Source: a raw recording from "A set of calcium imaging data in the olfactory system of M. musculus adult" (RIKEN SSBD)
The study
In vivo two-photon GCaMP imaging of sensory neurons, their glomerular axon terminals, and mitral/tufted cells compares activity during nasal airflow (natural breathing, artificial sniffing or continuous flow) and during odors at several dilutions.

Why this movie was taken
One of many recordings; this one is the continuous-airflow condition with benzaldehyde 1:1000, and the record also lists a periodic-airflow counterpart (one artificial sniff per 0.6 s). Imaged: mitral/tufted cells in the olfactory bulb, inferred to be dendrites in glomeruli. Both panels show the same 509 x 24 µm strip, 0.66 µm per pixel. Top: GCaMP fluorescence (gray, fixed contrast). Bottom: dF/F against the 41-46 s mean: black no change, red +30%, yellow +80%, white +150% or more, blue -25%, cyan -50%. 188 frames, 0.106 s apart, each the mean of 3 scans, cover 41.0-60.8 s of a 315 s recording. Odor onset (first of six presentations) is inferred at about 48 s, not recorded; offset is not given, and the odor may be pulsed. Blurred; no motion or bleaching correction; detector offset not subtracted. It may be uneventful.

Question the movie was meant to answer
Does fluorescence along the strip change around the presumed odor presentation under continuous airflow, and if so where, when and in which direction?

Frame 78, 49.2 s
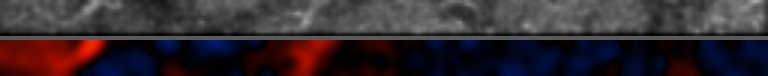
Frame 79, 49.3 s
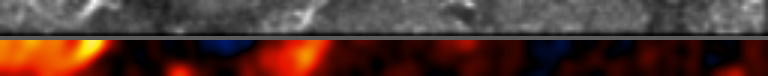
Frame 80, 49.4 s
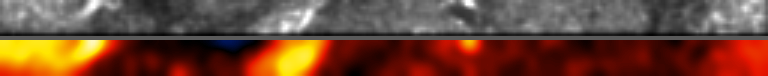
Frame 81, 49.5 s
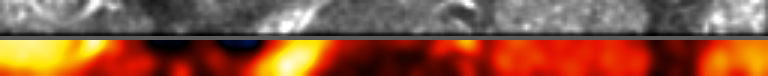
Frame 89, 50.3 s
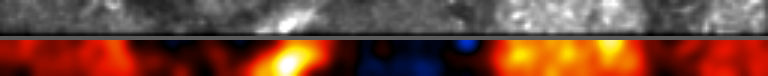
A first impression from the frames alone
A slow, repeating burst sequence of about 0.7-1 s continues in one glomerulus-like unit under steady airflow and partly alternates with its neighbours. The dendrites of this stretch rise as a unit at about 49.0 s (+8%), 49.7 (+95%), 50.4 (+60%), weakly at 51.4, then at 52.2 (+16%), 53.0 (+11%) and 54.0 s (+14%). Most intervals are 0.7-1.0 s. The dimmer end bursts at 49.5 and 50.1 s. The second of these falls in the trough of the 100 µm stretch, and that stretch also falls back to its mean at 49.2 s just as the dimmer end starts. Steady flow should remove an imposed sniff rhythm, so repetition and different phases point to a rhythm generated in the bulb or an uncontrolled rhythmic input. Known candidates are intrinsic bursting of external tufted cells and delayed periglomerular inhibition. Pulsed odor or the animal's own breathing could do the same, but a common pulse would need unit-specific delays. The later peaks are small and irregular, so true periodicity is unproven.

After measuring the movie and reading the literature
Odor response comes in two staggered waves
In one odor trial under steady airflow, three of seven regions of a mouse olfactory bulb strip clearly lit up twice about 0.5-0.7 s apart, each region with its own delay that was nearly the same under pulsed airflow, and the small later bursts in one region were not shown to be a rhythm.

A repeating rhythm is not supported: the tests that could be run were negative or weak, and the decisive ones (six presentations, breathing, odor concentration, drug block) cannot be run on these files.

What is seen. Under steady airflow the ~100 µm stretch makes two large waves, +160% at 49.69 s and +105% at 50.43 s. Of seven regions, three show a second rise of at least 3 baseline SD, two are marginal and two have a single wave. The 48.95 s rise counted as burst one precedes the shared onset and looks like pre-odor events.

The firmest result is about delay. The dimmer end leads the stretch by about 0.3 s in both waves, so its second wave lands in the stretch's trough. Across seven regions the delays under steady flow predict those under pulsed flow (Spearman 0.89, largest difference 0.06 s), with the right end and patch swapping or tying in order. Thus a fixed, region-specific latency explains the early 'alternation'. It rests on one trial of each condition. Later, one of five regions, the patch, is clearly opposed to the stretch; two are in phase.

The later peaks are small. They exceed pre-odor peaks in the regional mean, and variance is raised at 51.5-55.5 s. Yet only one of four (54.04 s) stands out above 1.5 SD in every quarter of the stretch, and one could not be scored because of the filter. Similar events occur before odor and at 58.5 s. Autocorrelation gives p=0.07, no better than baseline. Three late intervals look regular (p=0.02, uncorrected), and a synthetic 5% rhythm would be missed, so a weak rhythm is not refuted.

Causes are untested. Residual sniff pulses are excluded by the middle strip: 32-35% amplitude at 0.6 s under pulsed flow, at most 1.5% here. A brief double odor pulse, or inhibition and rebound in the bulb, could each make the second wave.

Could processing have produced it? Averaging three scans attenuates an aliased heartbeat to 5-17% and cannot make the large waves. Saturation is slight and lowers the first peak. The excerpt shows one of six presentations, which matters most: regularity and replication cannot be judged.

Nearest paper opened: PMC6597857 reports diverse latencies and multiphasic mitral/tufted responses to single inhalations; PMC3027679 reports no slow field-potential rhythm from continuous airflow in rats. What is left is one example under steady odor flow. The source paper was not found; Fig7-S7 in the file name suggests it may plot these traces.

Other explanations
1. Bulb-generated slow rhythm (tufted-cell bursting, delayed inhibition), ~10%. For: late intervals 0.74-1.06 s; imposed sniff rhythm absent; more late variance than baseline. Against: autocorrelation p=0.07 and no better than before odor; 1 of 4 later peaks stands out in all quarters; the 0.87 s period was picked afterwards. The test has low power: an added 5% sine is missed and an 8% one gives only r=0.29.

2. Brief double odor pulse or two-edged plume at onset, ~15%. Not excluded for the two large waves. Against: 2 of 7 responding regions show no second wave.

3. Odor pulsed every 0.6 s throughout, ~5%. The right end follows 0.6 s cycles under periodic flow (55% amplitude) but not here; indirect, since airflow is also needed for that amplitude.

4. Residual sniff pulses in the 'continuous' flow, <3%. The middle strip, an airflow reporter, has 32-35% amplitude at 0.6 s under periodic flow and 0.3-1.5% here.

5. Breathing or pulse, ~5%. Breathing is unrecorded. Averaging 3 scans samples at 9.4 Hz; an 8-9 Hz heartbeat would alias to about 0.4-1.4 Hz but be cut to 5-17%, and would be expected before odor too.

6. Motion or display artefact, ~2%. Lateral shifts are tiny; axial motion was not measured directly, but regions differ in sign and timing.

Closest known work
Nearest: PMC6597857 (opened, passages). Same: two-photon mitral/tufted imaging, varied latencies, and inhalation-linked patterns that 'could include multiphasic excitatory components', rare or absent in sensory neurons. Differs: single artificial inhalations. Left as new: only an example under continuous airflow, with regional delays matching a pulsed-flow trial.

PMC3027679 (opened, passages): in rats continuous nasal airflow never induced a slow field-potential rhythm, and mitral cells fired continuously. Same: steady flow. Differs: deodorized air for the field-potential test, electrophysiology.

PMC3432043 (opened, passages): says, citing others, that slow patterning was not observed during continuous odor stimulation; intrinsic currents may shape slow membrane oscillations. Differs: freely breathing rats, intracellular.

PMC8059884 (opened, passages): diverse, sometimes biphasic glutamate input to mitral/tufted dendrites. Differs: input sensor.

PMC7244196 (abstract only): infra-slow rhythmic mitral ensembles in the accessory bulb; a different structure.

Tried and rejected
Burst one at 48.95 s: rejected. General alternation between units: rejected; fixed delay early, 1 of 5 regions opposed late. Rhythm by autocorrelation: not significant, low power. Whole-region confirmation of all four late peaks: 1 of 4 at >1.5 SD in every quarter, one not scorable. Locking to 0.6 s: vector strength 0.44 versus 0.88 at a post-hoc 0.87 s. A double wave in every responding region: rejected, 3 of 7 clear. Residual airflow pulses: rejected with the middle strip as control. Lateral motion, saturation, duplicate frames: not the cause.

